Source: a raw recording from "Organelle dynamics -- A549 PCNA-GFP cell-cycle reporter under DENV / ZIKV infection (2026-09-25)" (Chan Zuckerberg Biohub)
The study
Live A549 human lung adenocarcinoma cells, endogenously tagged with PCNA-GFP and seeded at 70,000 per well, were left uninfected or infected with dengue or Zika virus at MOI 5, then imaged on a light-sheet and label-free microscope. PCNA-GFP is a cell-cycle reporter that marks DNA replication foci in S phase.

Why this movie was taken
It is one of 33 fields of the dengue well (MOI 5), part of a collection comparing organelle and cell-cycle dynamics between infected and uninfected cells; it was not chosen for what it shows. Left: PCNA fluorescence (white), a projection that may not span the cells' whole depth, gamma 0.55, fixed contrast; the brightest parts can saturate. Right: label-free phase of the same field, one plane. 91 frames, 30 min apart, from 3 to 48 h after infection; 0.227 µm per pixel. Virus was added before filming, and no channel reports which cells are infected. Bleaching, drift and focus are uncorrected. Fields of one well can overlap, so they are not independent replicates.

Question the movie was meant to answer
How, if at all, do PCNA signal, cell-cycle progress and cell appearance change over time in a dengue-exposed culture, and does this differ from uninfected or Zika-exposed cultures?

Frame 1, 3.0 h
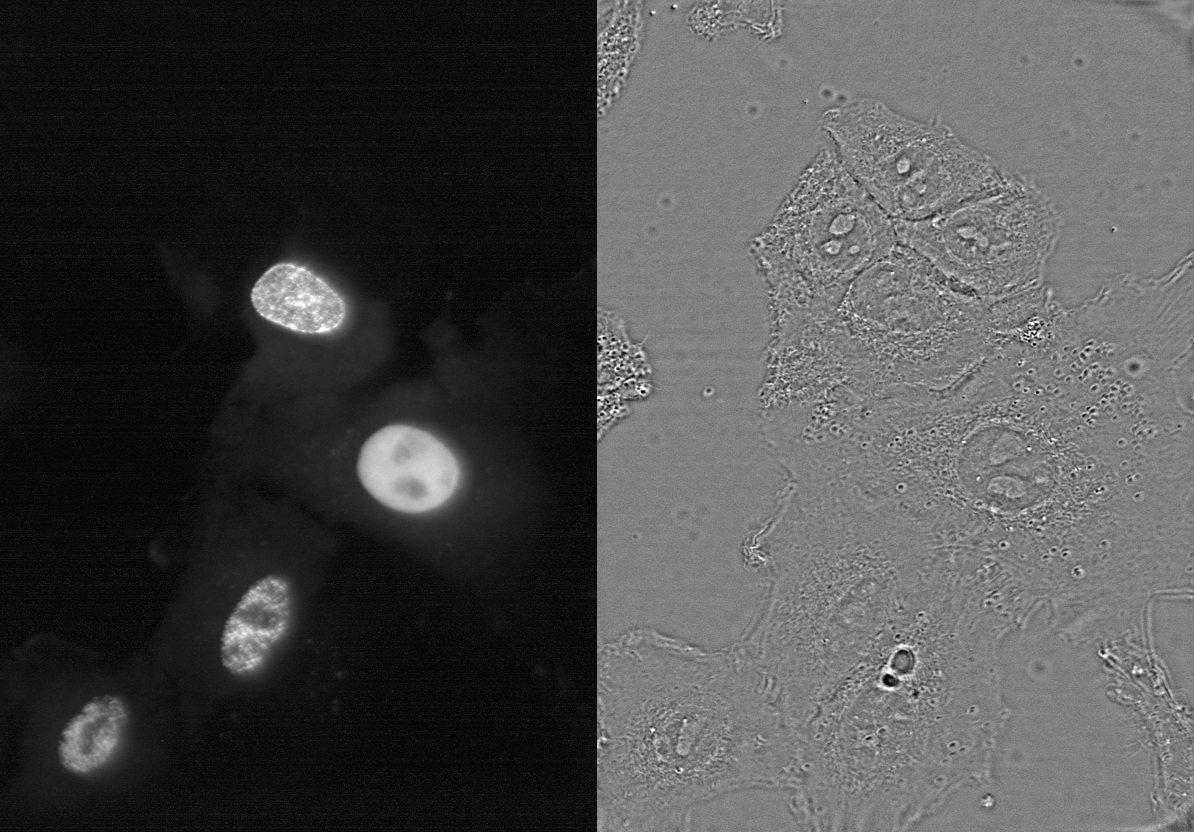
These are A549 lung carcinoma cells cycling under dengue exposure, with endogenous PCNA reporting DNA replication. PCNA is the sliding clamp that tethers polymerases to DNA: outside S phase it is mostly diffuse in the nucleoplasm, and in S phase it gathers at replication sites whose pattern shifts from many fine foci, to the nuclear and nucleolar edges, to a few large late clusters. Dengue replicates its RNA on ER membranes in the cytoplasm, so any effect on the cycle would probably be indirect. At 3 h, other work would place the virus around entry and first translation; nothing here shows which cells are infected.

The cells are out of step. Two lower nuclei carry many fine foci that spare the nucleoli, fitting early S. One cell in the upper cluster concentrates PCNA along its nuclear rim and in an interior patch, suggesting mid S. The largest nucleus is bright and smooth, with PCNA excluded from its nucleoli; its size suggests G2, though G1 is possible. The other three cluster cells, and one beside the refractile body, have phase-visible nuclei but almost no PCNA signal, perhaps because they are quiescent or untagged. The cells are spread and attached, with intact nucleoli and no overt cytopathic damage.

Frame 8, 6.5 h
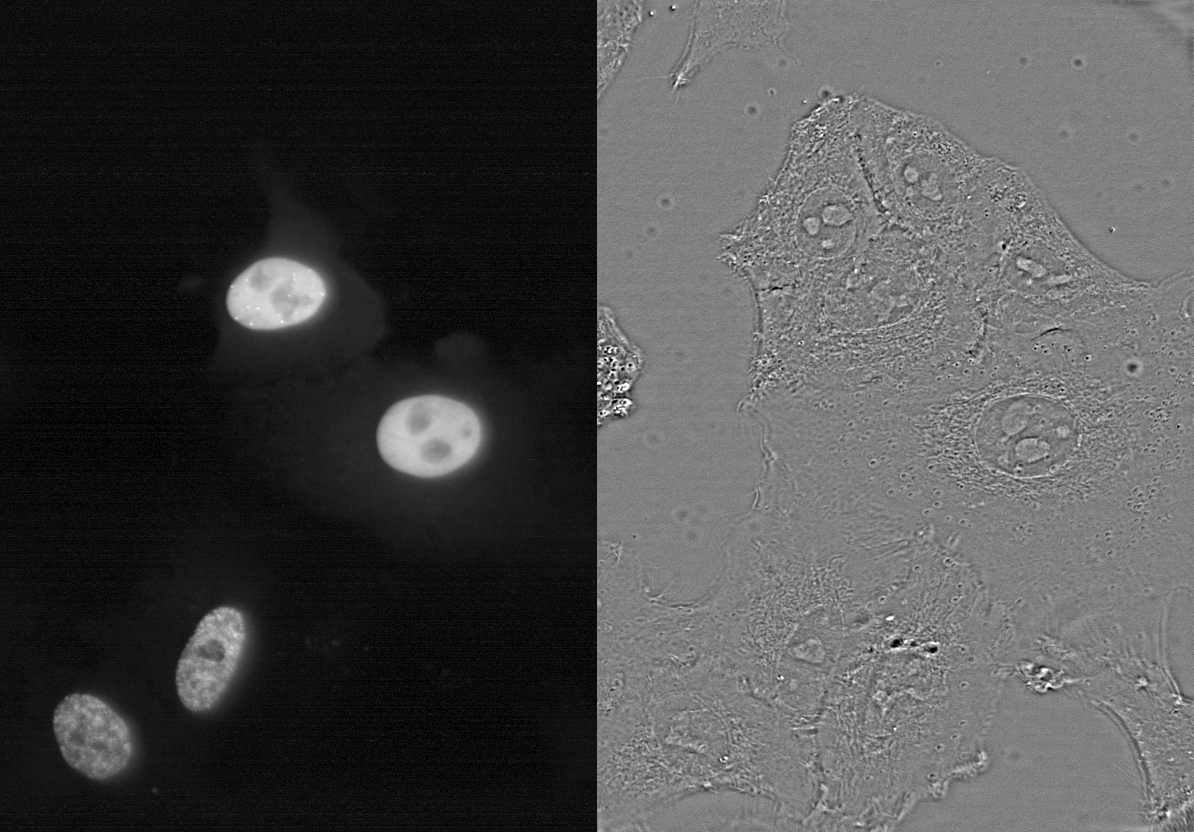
The upper PCNA-positive cell finishes replicating its genome. Its rim and interior foci coarsen into large, bright clusters by 5–6 h, as clamps concentrate where late, probably heterochromatic, DNA is copied. Between 6.0 and 6.5 h nearly all the clusters disperse, leaving a few specks in smooth nucleoplasm with clear nucleolar gaps. This marks the S-to-G2 transition: as the last Okazaki fragments are ligated, PCNA is unloaded (by ATAD5-RFC, from other work) and rejoins the soluble pool. The change is redistribution rather than necessarily new PCNA.

The two lower nuclei enlarge while keeping many fine foci, so they are still in S phase and have not reached the coarse late pattern. The largest nucleus stays smooth, with neither foci nor mitosis, leaving G2 or G1 open. The cluster's PCNA-negative cells remain negative but spread and attached. At least one dengue-exposed cell can therefore complete S phase, though its infection status is unknown.

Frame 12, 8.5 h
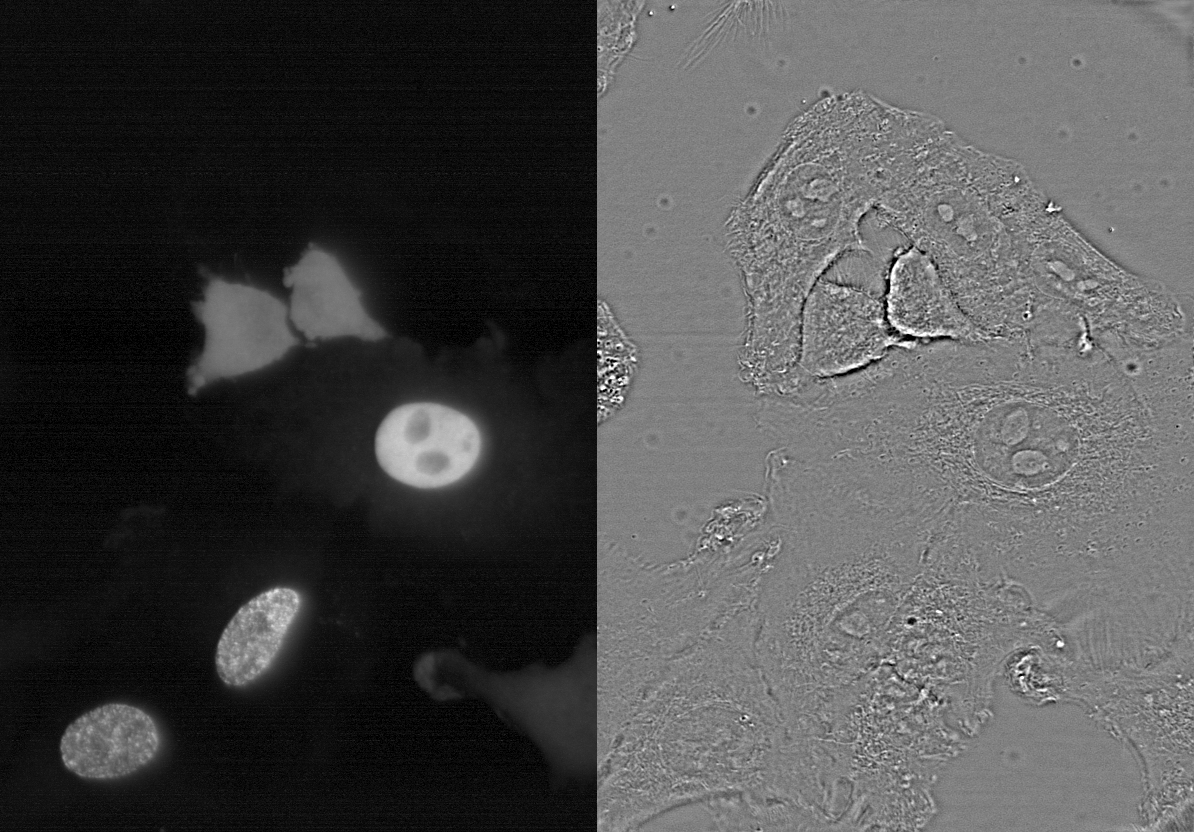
The cell that had finished S phase now divides, which supports the earlier S-to-G2 reading. Its last specks disappear by about 7.5 h, while the nucleus is still intact. By 8.0 h the cell has contracted, leaving retraction fibres, and PCNA fills the whole cell at lower brightness with no nuclear boundary. The nuclear envelope has therefore broken down, probably after CDK1 activation, and soluble clamp has spread into the cytoplasm. By 8.5 h two daughters are separated, but PCNA is still diffuse and not yet visibly reimported into nuclei. G2 lasted only about 1–2 h, and intact nucleus to two cells took at most 1 h.

The PCNA-negative cell beside the refractile granules rounds into a two-lobed shape with retraction fibres at 7.5 h, then respreads by 8.0 h. This resembles cytokinesis, though a transient contraction is possible; division would favour untagged over quiescent. The lower nuclei remain in S phase, with sharper foci. The largest stays smooth.

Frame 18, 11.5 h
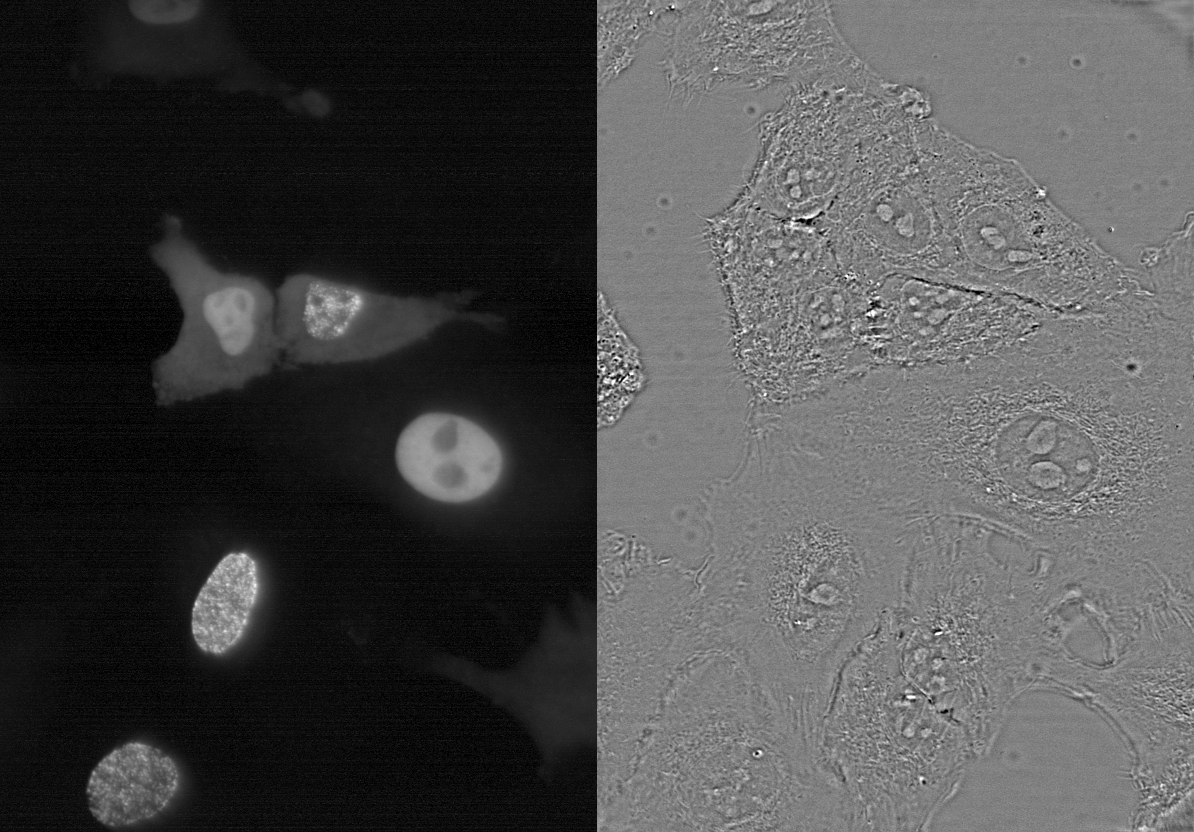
The two daughters rebuild nuclei and pass into G1, and one then appears to start replicating. By 9.0 h each has a closed envelope importing PCNA, with nucleolar gaps, although much clamp stays cytoplasmic. Between 11.0 and 11.5 h the daughter nearer the largest nucleus abruptly gathers its smooth PCNA into bright foci, while its sister stays diffuse. This fits origin firing and clamp loading by RFC after a short G1 of about 3 h, close to the roughly 4 h of the fastest uninfected cells filmed alongside. Its foci are coarse for early S, but those uninfected cells enter S with similarly coarse foci, so repair-associated loading is the weaker reading; persistence and progression would settle it.

A PCNA-negative cluster cell rounds into two lobes at 10.5 h, and the cluster later gains a nucleus. It therefore divided, so this cell at least is cycling and probably untagged. Paired nuclei beside the granules also support the earlier suspected division.

The lower nuclei stay in S phase, now beyond 8 h. The largest nucleus stays smooth without dividing, favouring long G1 or stalled G2 over the brief G2 seen earlier.

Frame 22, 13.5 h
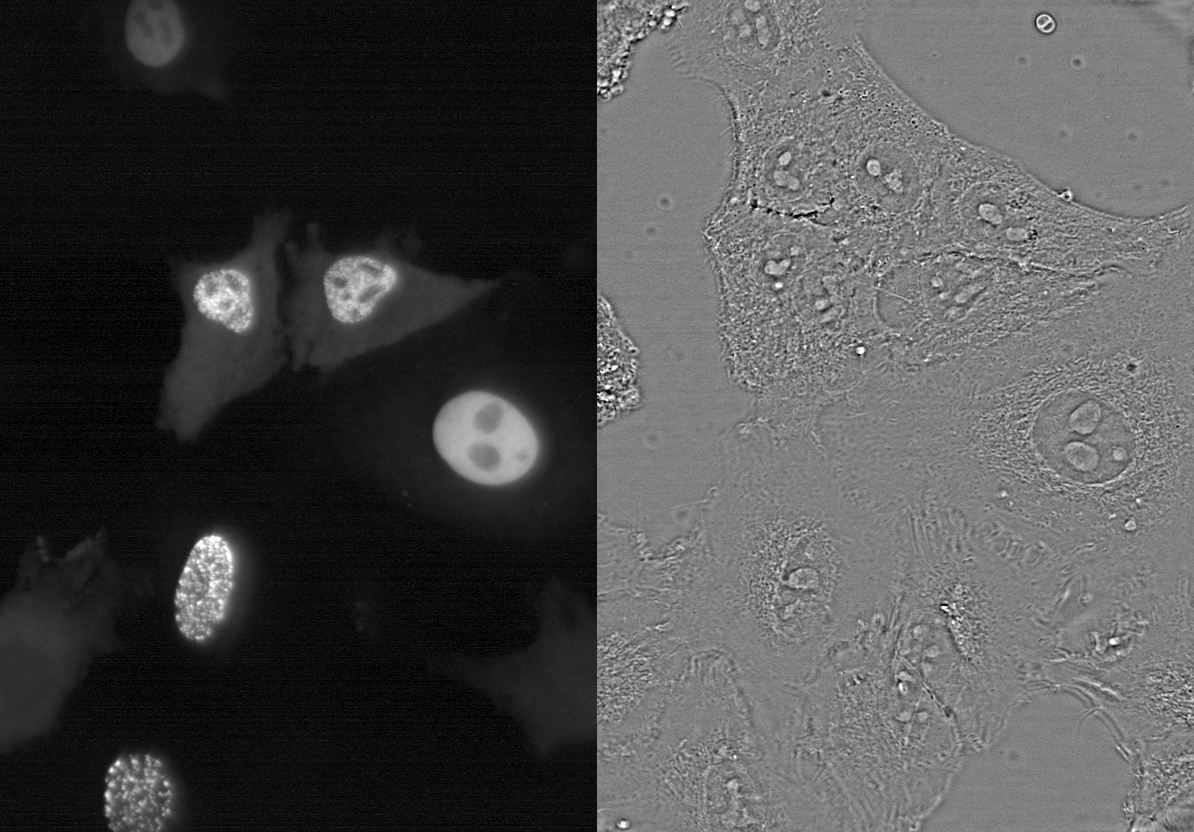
Both daughters are now replicating, and the second follows its sister by about half an hour to an hour. Its smooth PCNA turns faintly granular at 12.0 h and gathers into bright foci by 12.5 h. The first daughter keeps its foci for 2 h while its nucleus enlarges, so S phase is now much likelier than brief repair loading. The near-synchronous start after roughly 3–4 h of G1 suggests that they inherited similar licensing and CDK2 activity from their mother; in other cells, high CDK2 activity at birth shortens G1.

The two lower nuclei finally progress: their fine foci give way to fewer, brighter, more separate clusters, most clearly in the lowest nucleus by 13.5 h. Replication is therefore probably moving into mid-to-late S after more than 10 h. That pace is ordinary, because S phase lasts about 14–15 h in uninfected cells filmed alongside.

The largest nucleus stays smooth and intact, further weakening an ordinary short G2. The cells remain spread, with no overt cytopathic damage.

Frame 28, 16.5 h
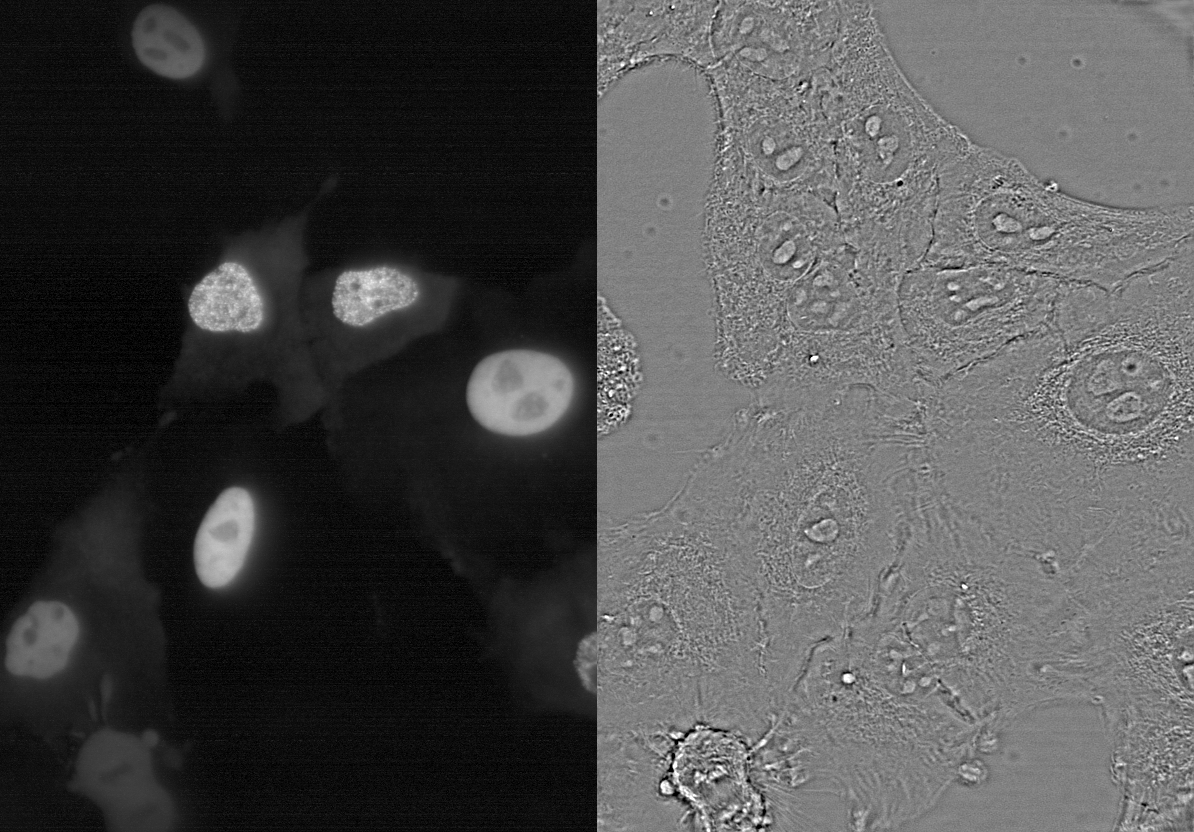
Both lower cells finish replicating their DNA, and the lowest goes straight on into mitosis. Their S phases (at least 11 and 12.5 h within the filmed time) were neither arrested nor clearly slow, since uninfected cells filmed alongside take about 14–15 h. In the lowest nucleus, most foci dissolve by 14.0 h and all are gone by 14.5 h. After about 2 h of G2, the cell has rounded on retraction fibres and PCNA fills it without a nuclear boundary, so its envelope has broken down. A faint darker band across it may be aligned chromosomes excluding the clamp. Its neighbour reaches the coarse late-S pattern by 15.0–15.5 h, then loses every cluster by 16.0 h, consistent with rapid clamp unloading into G2.

The two daughters' nuclei enlarge and their coarse foci become a dense, fine meshwork, probably as more origins fire; this sustained progression makes repair loading unlikely. A cell crawling in at the left brings a largely smooth nucleus, while one at the right edge shows granular PCNA, perhaps early S. The largest nucleus remains smooth and undivided.

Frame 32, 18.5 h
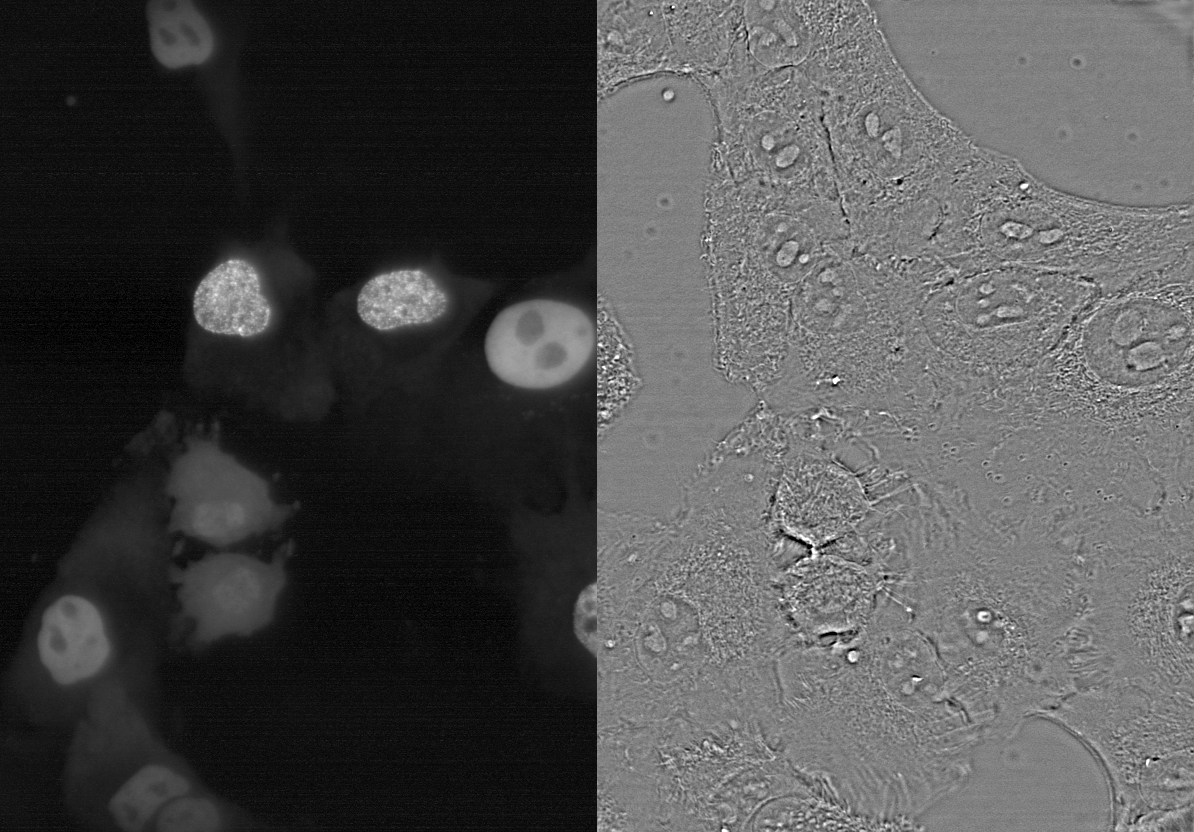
The second lower cell completes mitosis, so both lower cells have now divided. After about 1.5–2 h of G2, its nucleolar gap blurs into a pale band by 17.0–17.5 h, with clear nucleoli lost in phase by 17.5 h while PCNA is still nuclear. This fits prophase, when, from other work, CDK1 shuts off rRNA transcription and nucleoli disassemble. By 18.0 h the cell has rounded, and a metaphase plate excludes the freely dispersed clamp; the band seen earlier in the lowest cell was therefore probably a plate too. By 18.5 h two daughters are joined only by a narrow bridge, and PCNA is slightly enriched in their reforming nuclei, so import has begun.

The lowest cell exits mitosis faster than it replicated: it has respread by 17.0 h, and by 18.5 h paired nuclei show nucleolar gaps, as in early G1. The older daughters stay in S phase with a dense meshwork of foci, and the largest nucleus remains smooth. Cytopathic damage is still not evident.

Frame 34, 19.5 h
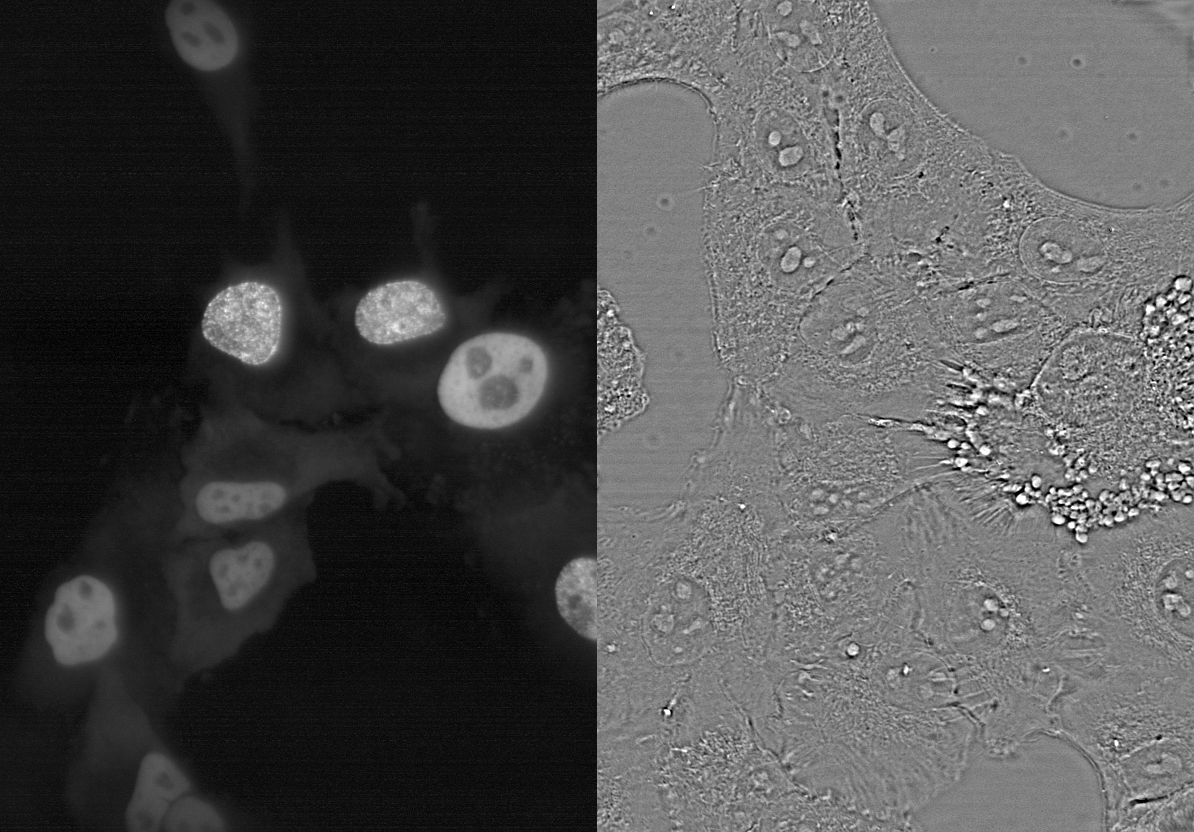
The cell with the largest, smooth nucleus abruptly loses its spread shape. At 19.0 h it is still flat, but by 19.5 h it has drawn in toward its nucleus, leaving retraction fibres and a margin crowded with round blebs. Blebs form where actomyosin pressure lifts membrane off the cortex, so strong contraction and detachment are likely. Its PCNA remains nuclear around clear nucleolar gaps, so the envelope is still closed. Mitotic entry from a long G2 is possible, but the persisting nucleoli and extensive blebbing also fit early apoptosis; envelope breakdown and a plate, or nuclear shrinkage, would decide. This is the first candidate for overt damage, but nothing ties it to dengue.

The newest daughters separate and flatten by 19.0 h, and their nuclei regain nucleolar gaps and import clamp, fitting early G1; one spreads toward the contracted cell. The older daughters remain in S phase, as probably does the granular nucleus at the right edge.

